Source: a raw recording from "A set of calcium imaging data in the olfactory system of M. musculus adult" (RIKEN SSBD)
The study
In vivo two-photon GCaMP imaging of the adult mouse olfactory system (sensory neuron cell bodies, their axon terminals in glomeruli, and mitral/tufted cells), comparing activity during nasal airflow and during odors at several dilutions.

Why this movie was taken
It is trial 1 at airflow rate 50 (probably mL/min) in field anterior3, one of a series that repeats trials at several rates (50, 100, 200 and 300 are listed) so that responses to airflow can be compared. It shows mitral/tufted cell dendrites in glomeruli of a living mouse; the GCaMP variant is not recorded. Both panels show the same 509 x 509 µm field (1.99 µm per pixel). Left: fluorescence in gray, fixed contrast, gamma 0.8, lightly smoothed. Right: dF/F against the mean of 0-9 s, 4 µm blur, detector offset not subtracted; black no change, red +30%, yellow +80%, white +150% or more, blue -25%, cyan -50%. There are 104 frames, 0.429 s apart, each a 3-frame running mean, covering 0.0 to 44.2 s of a 45 s recording. Stimulus times are not recorded; onset near 13 s is only inferred from other sampled trials, and the offset is unknown. There is no motion or bleaching correction. Sniffs cannot be resolved; fast flicker or banding may be aliasing.

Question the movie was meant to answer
Does fluorescence in the mitral/tufted cell dendrites change during nasal airflow at this rate, and if so where, when and in which direction?

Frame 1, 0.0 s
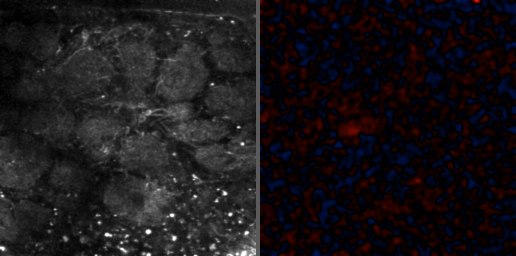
The mitral and tufted cells, the output neurons of the olfactory bulb, fill this field with their dendrites. Each pale, rounded domain, mostly about 70-110 µm across, is a glomerulus in which their GCaMP-filled apical tufts branch finely. Brighter strands in the gaps are probably dendritic trunks or processes of superficial tufted cells. Dark spaces should hold unlabelled periglomerular cells and vessels; the bright puncta near one edge are of uncertain identity.

From other work, sensory axons expressing one receptor type converge on each glomerulus and release glutamate onto these tufts, while local interneurons supply inhibition. Sensory neurons can also respond to the mechanical force of air, so airflow alone could excite some glomeruli and, through inhibition, quiet others. GCaMP brightens as dendritic calcium rises with synaptic input and spiking, so the experiment asks which glomeruli go up and which go down.

The network is now in its pre-stimulus state, judging by the inferred onset. Most glomeruli sit near their own baseline, with only fine-grained noise around zero. One glomerulus left of the central dendritic strands is modestly above its 0-9 s mean, across a patch of roughly glomerular size. That is probably spontaneous or breathing-related activity, although a single frame cannot establish it.

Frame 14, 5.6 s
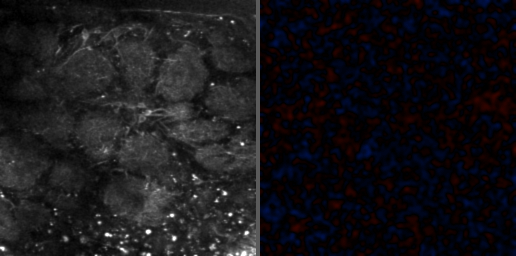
The mitral and tufted cells remain at rest, with no sustained rise or fall in dendritic calcium across the glomeruli. The glomerulus left of the central strands has lost its initial excess by 0.9 s, falls slightly below its mean at 3.4 s, by about 3% in a patch inside its outline, and is near its mean again by 4.7-5.6 s. That fits small spontaneous or breath-linked changes around a resting level better than a lasting active state, though the start of the recording is also noisier, so a one-off fluctuation remains possible.

One glomerulus near the right-hand edge moves about as weakly, roughly 3% below its mean at about 1.7 s and 2-3% above it at 4.7-5.6 s. Its tufts may be following slow changes in sensory drive or local inhibition, but the shift is barely above noise and could equally come from aliased breathing or slight tissue movement. Other faint patches and bands change place between moments, so they do not identify responding glomeruli. The dendritic layout holds steady, giving a usable baseline for any later airflow response.

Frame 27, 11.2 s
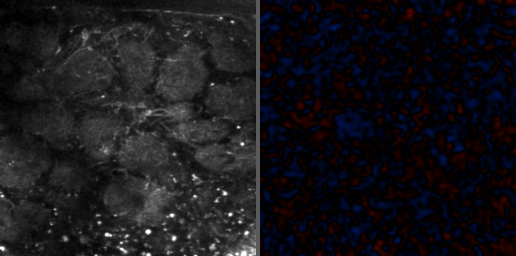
The mitral and tufted cells are still at rest, without a sustained airflow response before the inferred onset near 13 s. Their dendritic calcium probably fluctuates weakly, glomerulus by glomerulus. The glomerulus left of the central strands rises slightly at 6.4 s and sits slightly below its mean at 10.3-11.2 s, about 3% each way, so it keeps wandering around a resting level.

Other domains shift briefly at different moments: the elongated glomerulus right of the strands is up at 7.3 s, the large lower one down at 8.6 s, and one at the lower left up by about 6% at 9.4 s but nearly back by 11.2 s. Several patches roughly match glomerular outlines, as expected if tufts sharing one receptor's input fluctuate together with spontaneous or breath-linked drive. Aliased breathing could also produce this, especially where neighbours at the same scan level rise together. The small dips are not evidence of inhibition, and the dendritic layout is unchanged.

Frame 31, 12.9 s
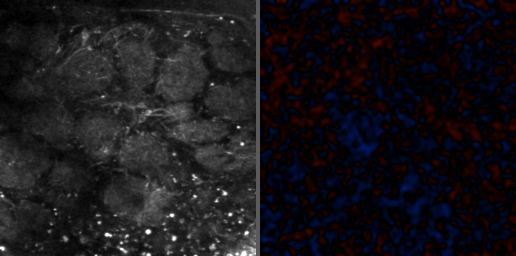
The mitral and tufted cells of one glomerulus, left of the central strands, stay in a low-calcium state as the inferred airflow onset approaches. The slight dip noted at 10.3-11.2 s fills out to roughly the glomerular outline by 12.4 s, at about 4-5% below the mean, and persists, patchier, at 12.9 s. It is little deeper than the brief dip at 3.4 s, but it lasts longer. Because the fall stops near the glomerular border, these tufts have probably lost shared sensory drive or gained local inhibition. This glomerulus has drifted up and down throughout the baseline, so it may simply have gone quiet. Slow drift in focus remains possible.

The dip precedes the inferred onset by more than the frame averaging can explain, so it is either spontaneous or the true onset is earlier.

The right part of the large lower glomerulus remains weakly low, by about 2-3%, as it has been since about 8.6 s, while the elongated glomerulus right of the strands rises faintly, by about 3%, at 12.4-12.9 s. A diffuse upper-left increase crosses glomerular borders, so it is poor evidence for receptor-specific excitation.

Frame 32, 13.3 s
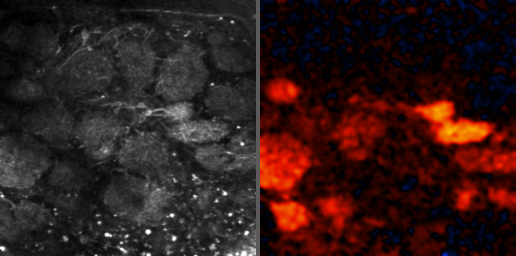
Excitation has now reached the mitral and tufted cells, and it is glomerulus-specific. Within one frame step, dendritic calcium jumps in the elongated glomerulus right of the central strands and the small one above it, to about +50-55% averaged over each. Weaker rises fill the large left-edge glomerulus, its small upper neighbour, lower-left domains and several on the right. Sharp glomerular borders and brightening in the raw image argue against tissue movement. The timing fits airflow onset, with sensory axons probably releasing glutamate onto tufts that share a receptor; mechanosensation or trace odor could supply the drive. Averaging probably understates these rises.

The large lower glomerulus barely changes despite responsive neighbours, so recruitment is selective. The upper glomeruli also stay near baseline, but raster scanning may have passed them before onset.

The glomerulus left of the strands reverses from its dip to a modest rise, so that dip was probably spontaneous, not airflow-evoked inhibition.

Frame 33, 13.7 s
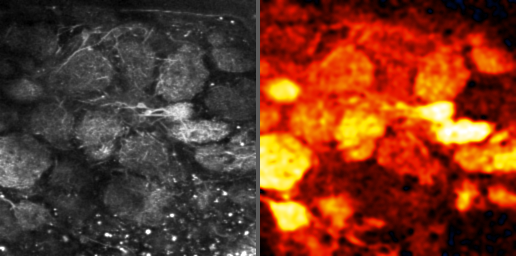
Airflow-associated excitation has spread to mitral and tufted cells in most glomeruli, with graded strength. Dendritic calcium reaches about +130-135% averaged over the elongated glomerulus and its small upper neighbour, and their cores touch +150%. It climbs to about +90-105% in the large left-edge glomerulus and two small left-hand ones, and to about +75% in the glomerulus left of the strands, whose earlier dip is now clearly reversed. The strands entering the small upper glomerulus also rise, so activity probably extends along connected dendrites.

The two large upper glomeruli go from near baseline to about +45%, and the one between them to about +30%. My scan-timing explanation for their apparent silence remains plausible, though slower or weaker recruitment would look similar. Running averaging stretches the onset over several frames, so its speed is uncertain.

The large lower glomerulus and the dim right-edge one above the elongated glomerulus still respond least, at roughly +10-15%, perhaps from weaker sensory input or stronger local inhibition. The milder rise between glomeruli may include superficial dendrites and out-of-focus signal. No glomerulus shows clear suppression.

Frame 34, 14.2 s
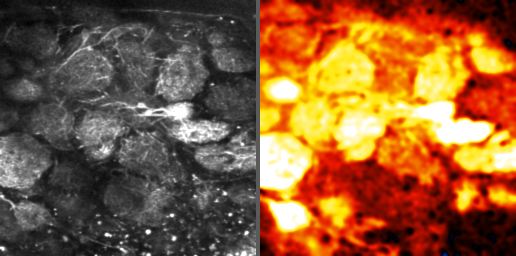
Airflow-associated excitation is still building in the mitral and tufted cells, and the glomeruli keep their graded order. The elongated glomerulus, its small upper neighbour, the large left-edge glomerulus and two small left-hand ones now reach or exceed the +150% display limit, so they can no longer be ranked. The glomerulus left of the strands approaches that level, and calcium climbs further along the strands themselves, supporting shared activity between tuft and dendrite.

The two large upper glomeruli roughly double their response, to about +80-110%, while the one between them lags near +50%. That suggests real differences in drive, since scan timing alone should affect all three similarly.

The dim right-edge glomerulus now rises to about +30% within its own border, so it is a weak or late responder, perhaps understated by the uncorrected offset, rather than unresponsive. The large lower glomerulus still lags. Averaging could account for much of the apparent continued climb, and no glomerulus shows suppression.

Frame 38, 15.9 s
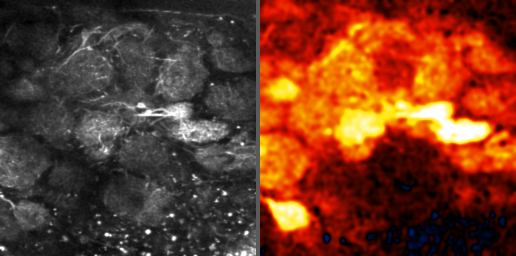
Airflow-evoked excitation of the mitral and tufted cells peaks around 14.6 s and then subsides at different rates in different glomeruli. The large left-edge glomerulus falls from about the display limit to about +50%, and the glomerulus just below the strands drops from nearly +60% to about +10%. The elongated glomerulus and its small upper neighbour remain close to +150%, so much of any decay there may be hidden.

The glomerulus left of the strands trailed the left-edge one at 14.2 s but now exceeds it, near +105%. The dim right-edge glomerulus peaks a frame later than most, near +55%, and keeps about two thirds of that, while the large upper glomeruli keep less than half of theirs. Indicator decay common to all these cells would not easily reorder them, so input or inhibition probably differs between glomeruli.

At faster flow in this same field, some excitation lasts until about 23-24 s, so the air is probably still flowing here. Sensory adaptation and interneuron feedback are therefore likelier than airflow ending, though a passing breath-linked surge remains possible. In odor experiments, mitral/tufted output can decline while sensory input stays fairly steady (PMC8474650).

The large lower glomerulus slips back toward baseline. Scattered sub-baseline specks among the puncta lack glomerular shape and do not demonstrate suppression.

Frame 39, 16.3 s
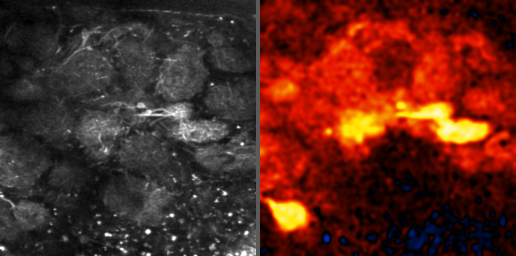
The mitral and tufted cells are losing their airflow-evoked excitation almost everywhere at once, which points to a shared loss of drive. The large upper and left-edge glomeruli fall from about +50-60% to roughly +25-33% in one frame step. The elongated glomerulus and its small upper neighbour drop well within the display range, to about +100%, so their decay is now visible too. Because excitation at faster flow in this field persists to about 23-24 s, airflow probably has not ended. Sensory adaptation, inhibition in the bulb or a passing breath could each explain the fall.

Glomeruli still differ in how fast they recover. The small upper-left one halves from about +90% to about +50%, whereas the glomerulus left of the strands, only slightly stronger at 15.9 s, keeps about +70%. The small lower-left glomerulus, near +95%, and the central strands also hold high calcium. Slower recovery probably reflects longer sensory input or weaker local inhibition, though differences in indicator saturation could contribute.

The large lower glomerulus sits near baseline without a clear undershoot, so there is still no evidence of suppression.

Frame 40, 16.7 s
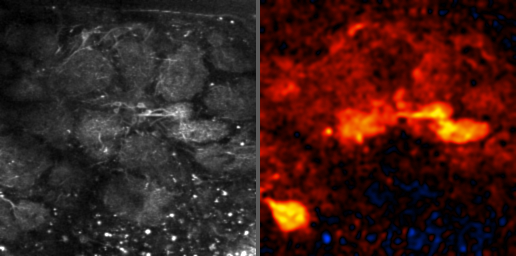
The mitral and tufted cells keep losing airflow-evoked calcium, and the weakly driven glomeruli are closest to rest. The large upper glomeruli fall to about +17% and the small upper-left one from roughly +50% to +27%. The glomerulus left of the central strands, which had held up, now drops to about +43%, so its recovery is delayed rather than absent. The small lower-left glomerulus declines least, staying near +70%, and is now the strongest, ahead of the elongated one and its small upper neighbour at about +57%. This spread suggests that most of the drive has gone and the remaining calcium is clearing from different peaks, with prolonged input or weaker inhibition probably sustaining the slowest glomeruli.

A compact spot beside the glomerulus left of the strands also outlasts its surroundings. It may be a soma or dendrite of a strongly activated cell.

The upper part of the large lower glomerulus now dips very slightly below baseline, by about 1%. Delayed inhibition or lost tonic input is possible, but the patch is faint and incomplete, and similar dips among the puncta make focus drift plausible too.

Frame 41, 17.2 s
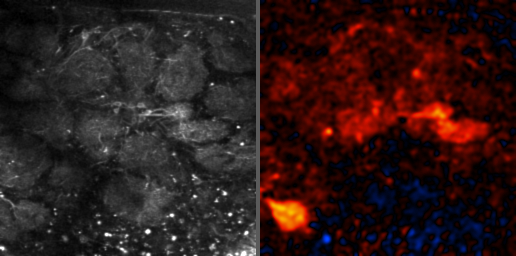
The mitral and tufted cells are clearing most of their airflow-evoked calcium, while one small glomerulus at the lower left stays active. The elongated glomerulus falls by half, from about +57% to +28%, and the glomerulus left of the strands by slightly more, to near +20%. The small upper neighbour clears more slowly, from about +58% to +36%, so it begins to part from the elongated glomerulus. The lower-left glomerulus loses least, holding near +55%, and remains the strongest. The matching falls in the first two fit shared indicator and calcium decay after drive ends. The slower two probably still receive sensory input or clear calcium more slowly, though indicator saturation at their peak could contribute.

The compact spot noted earlier persists, and others now stand out, one at the edge of the large upper-right glomerulus and one just above the glomerulus left of the strands. All could be tufted or other juxtaglomerular somata, where calcium often clears more slowly than in fine dendrites.

The dip in the large lower glomerulus deepens to about 2-3% but remains patchy and continues among the puncta, so focus drift still competes with delayed inhibition.

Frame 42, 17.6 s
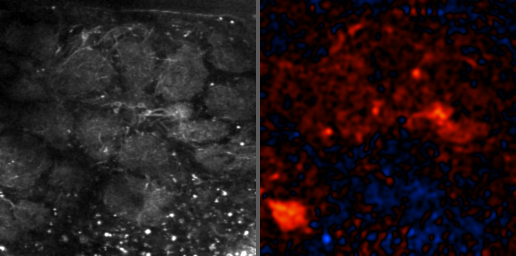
The mitral and tufted cells are in the late phase of recovery, and even the slowest glomerulus is now clearly losing calcium. The small lower-left glomerulus slips from about +55% to +35%, so its activity is prolonged rather than sustained. It still declines proportionally less than the elongated glomerulus, which halves to about +14%, and the one left of the strands, now about +8%. That keeps longer sensory input or slower clearance plausible.

The elongated glomerulus and its small upper neighbour separate further. The neighbour averages about +27%, with more than +40% in its core, probably helped by the thick dendrites entering it. The compact spots at the upper-right glomerulus and above the glomerulus left of the strands barely fade, supporting slow clearance in somata or thick processes, whereas the first-noted spot loses about a third.

The weak dip is deepest in the large lower glomerulus, about 4-5% below baseline, but it also touches the glomerulus below the strands and the outer field. Local inhibition or lost tonic input could act on the first, while the wider fall leaves focus drift possible.

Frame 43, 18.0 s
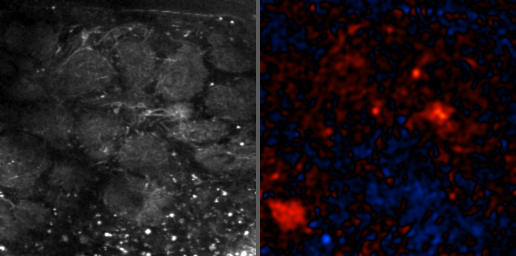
The mitral and tufted cells of most glomeruli are now close to resting calcium, leaving activity in a few slow structures. The glomerulus left of the strands is back at baseline, the elongated one is down to about +7%, and the large upper-left one keeps only a faint, patchy excess.

The slow sites no longer behave alike. The small lower-left glomerulus keeps falling, to about +23%, whereas the small upper neighbour fades only a little in its core, to about +37%, so that core is now the strongest site. The strands entering the neighbour fade while its core persists, which weakens my suggestion that those thick dendrites sustain it; a few slowly clearing tufts or residual sensory input are now likelier.

Of the compact spots, the one at the upper-right glomerulus and the one just above the glomerulus left of the strands persist, while the first-noted spot beside that glomerulus is clearing fast. The upper-right spot has a faint process leading away, as a tufted or other juxtaglomerular soma with a dendrite would.

The low area is deepest in the large lower glomerulus, about 5-6% below baseline. The same glomerulus goes low at this time in repeat trials, so random drift or bleaching is less likely than a consequence of airflow. Whether that is inhibition, lost tonic input or a repeatable tissue change remains open.

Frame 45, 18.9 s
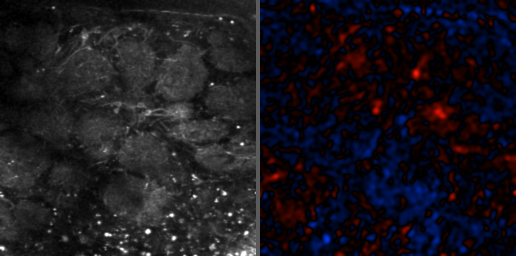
The mitral and tufted cells of the last strongly active glomerulus, at the lower left, are now nearly back to rest. Their calcium falls from about +23% to +6% in under a second, about halving with each step. That matches the rate at which the elongated glomerulus cleared earlier, so intrinsically slow clearance, which I had kept open, now looks less likely. Sensory drive or spiking probably just ended later here, although indicator saturation could also have delayed the visible fall.

The small upper neighbour also fades, to near +24% in its core and little elsewhere. The compact spots at the upper-right glomerulus and above the glomerulus left of the strands lose only a little, while the first-noted spot is gone, and thin streaks remain in the left-edge and lower-right glomeruli. Residual calcium is thus increasingly confined to probable somata and individual processes.

The glomerulus left of the strands now sits slightly below baseline, as do the right edge and tissue between glomeruli, each by a few percent at most. The large lower glomerulus is lower, by about 6-7%. The wide, shallow part of this dip fits a general loss of tonic drive, or slight focus drift; the deeper local part could also include inhibition.

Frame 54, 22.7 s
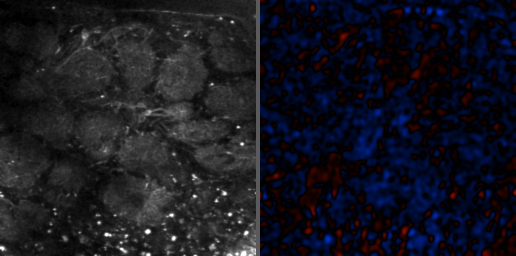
The mitral and tufted cells lose their last clear airflow-associated excitation here, and the final decay is not smooth. The core of the small upper neighbour holds near +20-25% until 20.6 s, weakens at 21.5 s and is almost gone by 22.3 s. A plateau followed by a fall fits residual sensory input or spiking that eventually stops better than slow calcium clearance alone. The compact spot at the upper-right glomerulus fades similarly late, while the one above the glomerulus left of the strands has already faded by 20.6 s, so these probable somata recover independently. A faint rise in the right-edge glomerulus at 21.5 s is gone by 22.3 s, probably spontaneous or breath-linked.

The glomerulus left of the strands stays about 5% below baseline, deepest along one sharp side from 19.7 to 21.5 s, and the large lower glomerulus stays about as low. Both also tend to go low at this time in repeat trials, though to varying degrees, so airflow probably contributes. The first was similarly low before onset, however. In odor experiments, low mitral/tufted calcium nearly always accompanies reduced glutamate input (PMC8059884), so lost sensory drive is at least as plausible as local inhibition. The shallower field-wide decrease, 1-2%, could also involve focus or blood volume.

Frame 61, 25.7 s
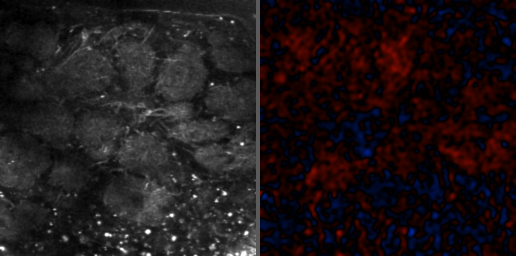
A second, much weaker wave of calcium is rising in the mitral and tufted cells, after they stay near rest until about 24.0 s. By 24.9 s the middle of the three upper glomeruli leads, near +7%, and its tufts fill most of its outline. The dim upper-left domain also climbs, as does a glomerulus between the left-edge and large lower ones, already faintly raised and distinct from the slow lower-left one. The right-hand glomeruli follow by 25.3-25.7 s.

The ranking differs from the airflow response: the middle upper glomerulus was a laggard then, while the small upper neighbour of the elongated glomerulus, so strong then, rises only faintly. Chance spontaneous activity is unlikely, because many of the same glomeruli rise at about this time in repeat trials. At faster flow, evoked excitation collapses between about 23 and 24.5 s, so the wave probably follows the end of airflow. Rebound, release from inhibition or returning breath-driven input could produce it, although a diffuse rise between glomeruli leaves some focus or blood-volume change open.

The glomerulus left of the strands stays low while neighbours rise, though its dip is shrinking, and the large lower one also lags. Because these lows lift as the airflow probably ends, bleaching cannot explain them, and weak suppression during airflow becomes more plausible.

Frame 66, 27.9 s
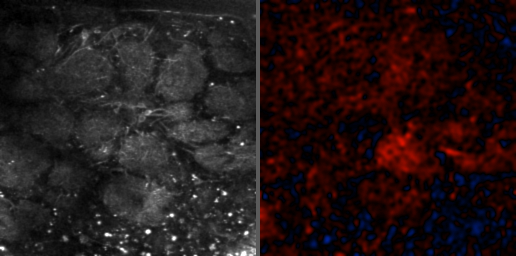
The second wave is breaking up into separate glomerular events, so the mitral and tufted cells of different glomeruli are probably driven at different times. The glomerulus between the left-edge and large lower ones fills to about +10-12% at 26.2-26.6 s, then fades to about +5% by 27.9 s. Meanwhile the glomerulus just below the central strands climbs from near baseline to about +15%, with a sharp border and a stronger patch, near +25%, where dendrites approach it. Dendrites at the far lower-left edge, beyond the slow lower-left glomerulus, also rise to about +12%. This turnover is hard to explain by focus or blood-volume change alone, though the diffuse upper rise remains ambiguous.

The newly leading glomerulus responded only moderately and briefly to airflow, so a simple replay of that input is unlikely. It leads the late wave in repeat trials too, so the drive is probably tied to the end of airflow, as rebound, altered local inhibition or returning breath-driven input would be.

A thin dendrite-like process beside the lower-right glomerulus stays raised throughout. The elongated and large lower glomeruli rise faintly, while the one left of the strands returns near baseline, so its earlier low state was reversible.

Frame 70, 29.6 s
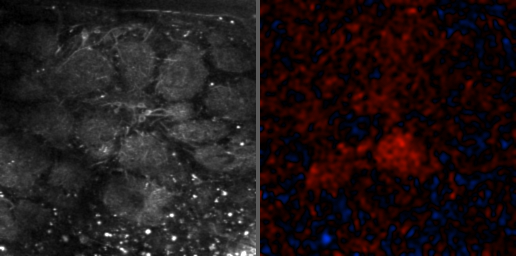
The second wave narrows mainly to two glomeruli, and the mitral and tufted cells below the central strands appear to have their own sustained drive. Their tufts hold about +13-16% from 27.9 to 29.6 s, inside a sharp border. Indicator calcium fell by about half per frame step in several glomeruli after the airflow response, so this plateau probably needs continuing sensory input or reduced inhibition. The stronger patch where dendrites approach, near +25%, stays in place, perhaps a few especially active cells.

The glomerulus between the left-edge and large lower ones rises again at 28.8 s, to about +8%, and stays up, so its earlier fade was a pause between events. Meanwhile the elongated glomerulus, the lower-right one with its dendrite-like process, and the large lower one slip back toward baseline by 29.2-29.6 s. These opposite changes argue against a shared focus or blood-volume shift.

The diffuse upper rise also thins. Part of the glomerulus left of the strands dips faintly again, too patchily to show inhibition.

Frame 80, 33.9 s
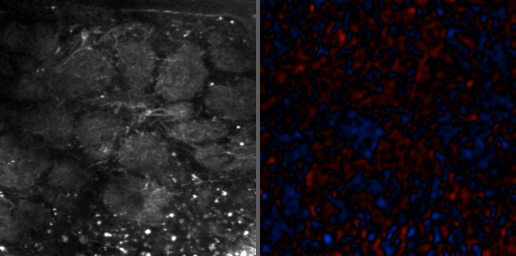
The mitral and tufted cells are leaving the second wave, each glomerulus at its own pace. Tufts just below the central strands hold about +13% until 30.5 s, weaken to about +6% by 31.8 s, linger near +5% through 33.0 s and keep about +3% at 33.9 s. That is slower than the clearance after airflow, so their drive probably tapers rather than stopping abruptly. The glomerulus between the left-edge and large lower ones stays near +7% until 31.8 s, then mostly falls within a second. The slow glomerulus of the airflow response, at the lower left, has its own brief event at 31.3-32.2 s, about +6%. The middle upper glomerulus keeps a faint excess until about 33.0 s.

Meanwhile the glomerulus left of the strands sinks from a patchy dip to a coherent one, about 4% below its mean from 32.2 s. The dip deepens as its active neighbour quiets, so inhibition driven by that neighbour is an unlikely cause. Having gone low before airflow and again near 20 s, these tufts are probably losing spontaneous drive that raised their baseline mean. Weaker lows at the left and right edges leave some contribution from drift possible.

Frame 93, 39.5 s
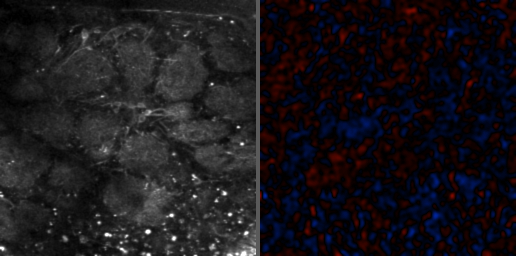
The mitral and tufted cells are mostly back near rest, with only weak activity still moving between glomeruli. Tufts just below the central strands keep a faint excess, about +3-4%, through 35.2 s and thin out between 35.6 and 37.8 s. That long tail supports drive that tapers rather than stops. The glomerulus between the left-edge and large lower ones becomes faintly active again by 39.5 s, about +3% on average. Having risen more than once in the second wave, its cells may receive intermittent spontaneous or breath-linked input, but this last rise is barely above its resting fluctuation.

The glomerulus left of the strands stays about 4-5% low throughout, becoming patchier at 39.5 s. Persistence while neighbours come and go fits lost tonic drive or sustained local inhibition, though not a demonstrated airflow effect. Weak, shifting lows on the right cross glomerular borders, so drift or bleaching may contribute there.

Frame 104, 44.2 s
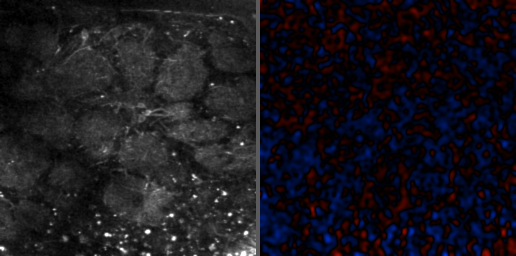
The mitral and tufted cells end the recording near rest, with only brief, weak changes between glomeruli. The glomerulus between the left-edge and large lower ones loses most of its slight excess by 40.3 s and shows none by 41.2 s, so this was at most another short event, probably spontaneous or breath-linked. The large lower glomerulus, which barely joined the airflow response, rises by about 2% at 43.3 s but is patchy again by 44.2 s, too briefly to show renewed drive.

The glomerulus left of the strands stays low until 41.2 s, returns near baseline at 42.1-42.5 s, then dips weakly. This repeated reversal fits fluctuating tonic input better than lasting airflow-evoked inhibition. A broader low at the left and lower left crosses glomerular borders by 44.2 s, so drift or bleaching may contribute.

Overall, the clear change is a strong, transient excitation beginning near 13 s, graded across glomeruli. It starts at the same moment, with nearly the same pattern, in repeat trials, so delivery of the air stream very probably caused it, by mechanical force or a trace odor. A smaller wave from about 24.5 s probably follows airflow ending. The weak lows between them may reflect suppression during airflow, but their cause is not established.

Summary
Mitral and tufted cells send apical tufts into glomeruli, where they receive input from sensory axons sharing one receptor type (known from other work). GCaMP here reports calcium in those tufts.

From 0 to about 13 s, the tufts stayed near rest, with fluctuations of a few percent. At 13.3 s, calcium jumped in several glomeruli, and by 13.7 s most had joined. The elongated glomerulus right of the central strands and its small upper neighbour reached at least +150%, while the large lower glomerulus rose only about 20%. Excitation peaked near 14.6 s and mostly subsided by 18-19 s, lasting longest in one lower-left glomerulus and the small upper neighbour, whose core faded by 22.3 s. From about 18 to 24 s the large lower glomerulus sat about 5% below baseline.

A weaker wave began near 24.5 s and moved between glomeruli until about 35 s. It averaged about +10% in the middle upper glomerulus and in one between the left-edge and large lower ones, and about +15% just below the strands. The cells ended near rest.

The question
The movie answers this largely. Fluorescence clearly changes: it rises in most glomeruli from 13.3 s, strongly at 13.7-14.6 s, then falls back over about 4 s. The sharp glomerular borders at 13.7 s and unequal recovery at 17.2 s support neural activity over tissue movement. The strongest responses lie right of the strands, at the left edge, at the lower left and left of the strands. The large lower glomerulus responds least.

The onset time and pattern repeat almost exactly in the other recordings from this field, so delivery of the air stream is very probably the cause; air force and trace odor are not separated. At rates 100 and 300, remaining excitation drops between about 23 and 24.5 s, so air probably flowed until then. The early decay here would then be adaptation or inhibition during airflow, not its end. A weak decrease before 24 s recurs in repeat trials, most clearly in the large lower glomerulus, and then lifts, so mild suppression is possible. Its cause is not established, and stimulus times remain unrecorded.

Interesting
1. Prolonged activity in one lower-left glomerulus. It held about +55% at 17.2 s while others cleared, then fell as quickly as they had. In the three repeats it was at only about +18-30% by then, so the delay is a feature of this trial. Its input or spiking probably lasted longer. I am fairly sure of the delay, less of the cause, since indicator saturation could contribute. Imaging its sensory axons and tufts together, with respiration recorded, would help separate these.

2. A second wave with a different ranking. Glomeruli only moderately excited at 13.7 s led it, and many of the same glomeruli rose at the same time in repeat trials, just as airflow probably ended. Rebound, release from inhibition or returning breath-driven input are candidates. Confidence is high that it is tied to the stimulus, low about the mechanism, as focus or blood volume may add to its diffuse part. Varying the airflow duration, with respiration recorded and a calcium-insensitive label, would test it.

3. Low states. The glomerulus left of the strands fluctuated about 4-5% below its mean, before airflow, again from about 19 s and for most of the time after 32 s, so tonic drive probably varies. The large lower glomerulus instead recovered near 24 s, as an airflow-linked decrease would. In odor experiments, low mitral/tufted calcium usually accompanies reduced glutamate input (PMC8059884). Confidence is moderate; glutamate imaging, no-airflow recordings and nostril occlusion could distinguish lost input, inhibition and drift.

